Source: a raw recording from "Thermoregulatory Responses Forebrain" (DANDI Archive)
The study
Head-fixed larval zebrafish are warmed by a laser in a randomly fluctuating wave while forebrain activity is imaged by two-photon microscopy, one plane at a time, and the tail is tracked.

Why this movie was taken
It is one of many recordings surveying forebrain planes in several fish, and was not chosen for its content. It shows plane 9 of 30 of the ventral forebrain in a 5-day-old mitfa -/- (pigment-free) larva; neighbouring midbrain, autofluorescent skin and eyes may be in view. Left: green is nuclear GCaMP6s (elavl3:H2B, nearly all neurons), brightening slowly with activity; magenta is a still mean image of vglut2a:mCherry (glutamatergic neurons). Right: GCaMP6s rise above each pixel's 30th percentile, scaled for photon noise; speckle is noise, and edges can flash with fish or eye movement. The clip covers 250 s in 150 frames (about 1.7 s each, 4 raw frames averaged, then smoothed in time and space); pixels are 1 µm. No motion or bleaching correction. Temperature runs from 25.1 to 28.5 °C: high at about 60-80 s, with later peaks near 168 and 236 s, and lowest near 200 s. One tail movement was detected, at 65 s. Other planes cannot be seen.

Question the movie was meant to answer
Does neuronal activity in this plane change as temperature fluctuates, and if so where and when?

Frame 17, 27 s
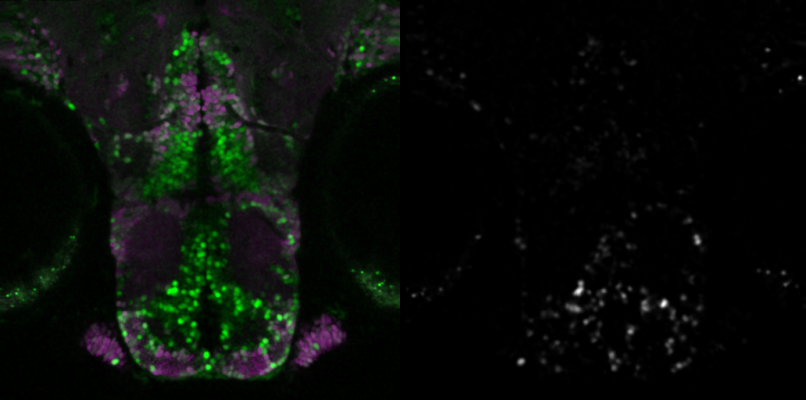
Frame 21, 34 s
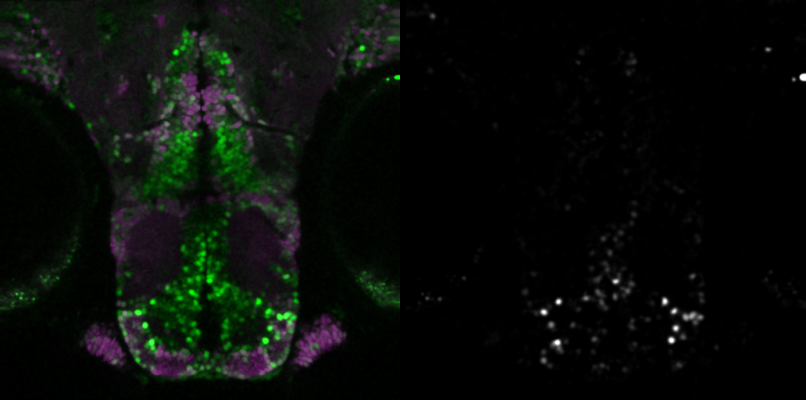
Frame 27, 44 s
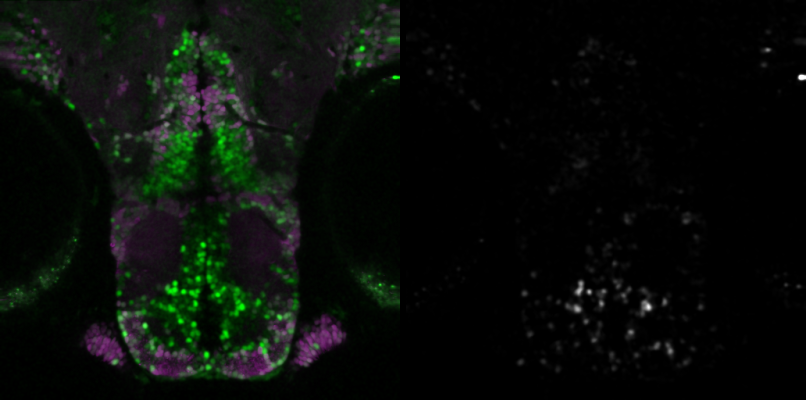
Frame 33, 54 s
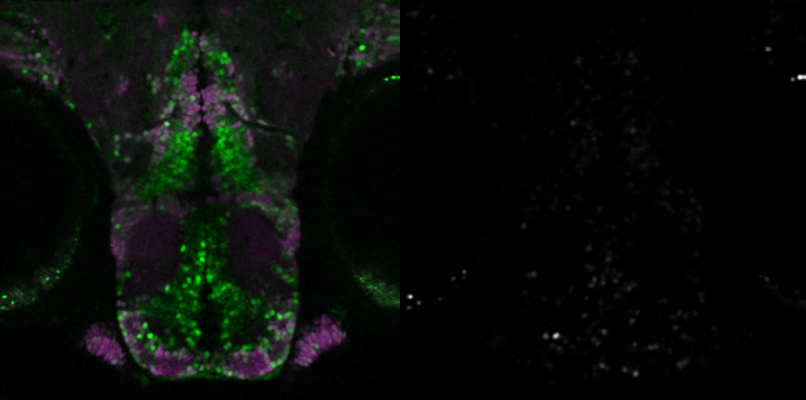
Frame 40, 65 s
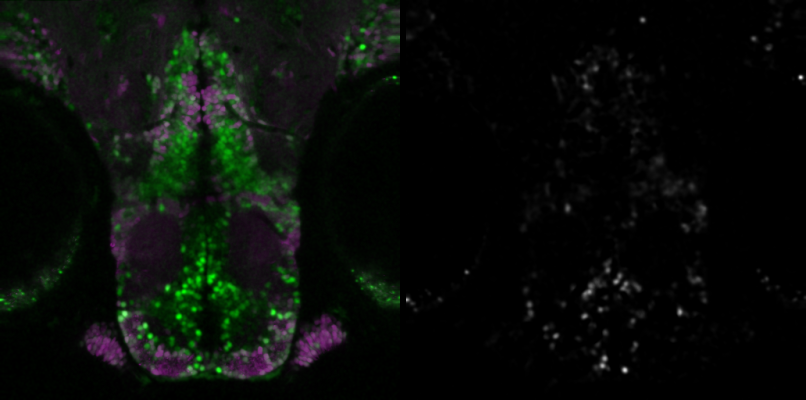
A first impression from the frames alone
Bulb-subpallium neurons fire in bilateral bouts that follow the rate of cooling, not cold itself. Seen: inner-border bouts peak near 28, 46, 72, 88, 102, 117, 180, 201 and 245 s. Each follows falling temperature by a few seconds and fades when temperature levels off. They start from warm (67 s) and near-coldest (196 s) conditions, and steady cold at 119-126 s does not sustain them. The notes give a correlation of 0.70 with cooling rate at a lag of about 5 s. Inference: these cells signal the derivative of temperature with a cooling sign, in a region better known for olfaction. The background names warming as the stimulus and describes no such population. Of three other fish, one shows a similar relation and two do not, so generality is open.

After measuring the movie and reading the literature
Fish forebrain neurons signal falling temperature
In one larval zebrafish about a fifth of the forebrain (telencephalon) neurons in view, on both sides, brighten a few seconds after temperature starts to fall, and a smaller or similar share does so in five other fish, but the study's own paper already describes cooling-sensitive forebrain neurons.

Tests that could not be run come first: cooling ramps from fixed baselines, a constant-temperature period, a heating-light control and axial motion correction. The cause of the response is therefore untested.

What is seen is a subset of telencephalic neurons that brighten as temperature falls. In the main fish 27 of 138 segmented nuclei follow the cooling rate (circular-shift 95th percentile 1; other fish's temperature traces 0). The mean of nuclei at the bulb-subpallium border gives r = 0.70 at about 5 s, the figure the first reader gave. Cells picked in one half of the recording are predicted in the other half by cooling (0.82, 0.89) and not by temperature (0.01, -0.36). Cells chosen from the other half rise in 13 of 13 cooling episodes, by an amount related to rate (0.72) and not clearly to starting temperature (0.38, p = 0.19). Rate predicts slightly better than the drop over 10 s in 9 of 12 half-recordings, so a derivative is favoured but not proven. A separate group of 19 nuclei follows warming.

Some measurements count against a simple reading. The image shifts with cooling (r = -0.51) and the dim background follows it too (0.41). With both removed 17 of 138 cells remain, against a null maximum of 3. Averaging and smoothing can blur lags but cannot lock cells to the stimulus. Some rises of the border mean do not follow strong cooling. Cooling cells occur outside the telencephalon as well, 26 of 400.

Two parts of the first account are not established: enrichment at the border depends on the box drawn (p from 0.02 to 0.11), and low vglut2a is not significant here and absent in the other three ventral planes.

All five other fish have more cooling cells than shifted controls allow. After background removal this is clear in three and marginal in two. A population mean that follows cooling appears in one of the three other ventral planes, as the first reader said.

The finding is already published from this dandiset. PMC10310322 reports that cluster 4 of its temperature receptive fields is enriched in the forebrain and responsive to cooling, and its Figure 7 caption describes it as the decreasing first derivative. What would be left as new is the position and transmitter type of the cells within the telencephalon, and the evidence for either is weak. The movie is best kept as a clear single-plane example of a known cell class.

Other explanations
1. Absolute cold: unlikely in the main fish (held-out r with T 0.01, -0.36). Other fish give held-out T values from -0.41 to 0.41, inconsistent in sign.
2. Motion, axial movement or background: about 4% as the whole cause. It contributes: y-shift r = -0.51, background r = 0.41, and 10 of 27 cells fall below threshold after both are removed. 17 of 138 remain against a null maximum of 3, and warming cells of opposite sign lie in the same field (13 remain). Axial motion is not measurable (still mCherry). In 15976489 background could account for much (11 falls to 4).
3. GCaMP brightness changing with temperature: very unlikely; it would follow T in all nuclei (inference).
4. Spontaneous rhythm: unlikely; wrong-fish traces 0, and 13 of 13 held-out episode rises.
5. Tail movement: unlikely; one movement, median r = -0.07.
6. Rebound after heat inhibition or heating-laser OFF: not excluded; all cooling here is laser heat withdrawn.
Processing: 4-frame averaging and 1-2-1 smoothing (about 1.7 s frames) blur lags and cannot create stimulus locking; the 30th-percentile panel was not used for traces. The 250 s clip is an excerpt (raw frames 551-1150 of 1182), chosen without reference to these cells as far as the caption tells; the rest was not seen.

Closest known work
PMC10310322 (opened, in passages; source paper, eLife 2023) is nearest: same data, negative first-derivative temperature neurons enriched in the forebrain. Left as possibly new: only the position within the telencephalon and transmitter type, neither established here.
PMC12151342 (opened, in passages; same lab, 2025): thermosensory receptive fields for swimming; no forebrain cooling population in the passages read.
PMC9946826 (search opening only): mouse cortical neurons responding to cooling and/or warming. PMC3765683 (search opening only): coolness-activated Grueneberg ganglion neurons in mouse nose.
PMC5985529 (2018 heat circuit): not in the open collection. Palieri 2024: not found; the id tried led to an unrelated paper.

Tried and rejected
Absolute-temperature coding (1 cell above 0.5 and 4 below -0.5, no excess over shifts). Border enrichment (box-dependent). vglut2a bias (inconsistent; an earlier draft's statement that it is reversed in 15976487 is withdrawn, p = 0.56). Separating rate from drop (lean only). Epithelial source (1 of 28 raw, 2 of 28 after displacement removal, null 95th percentile 0). Amplitude law of 0.93 (inflated by selection; 0.72 with held-out cells).

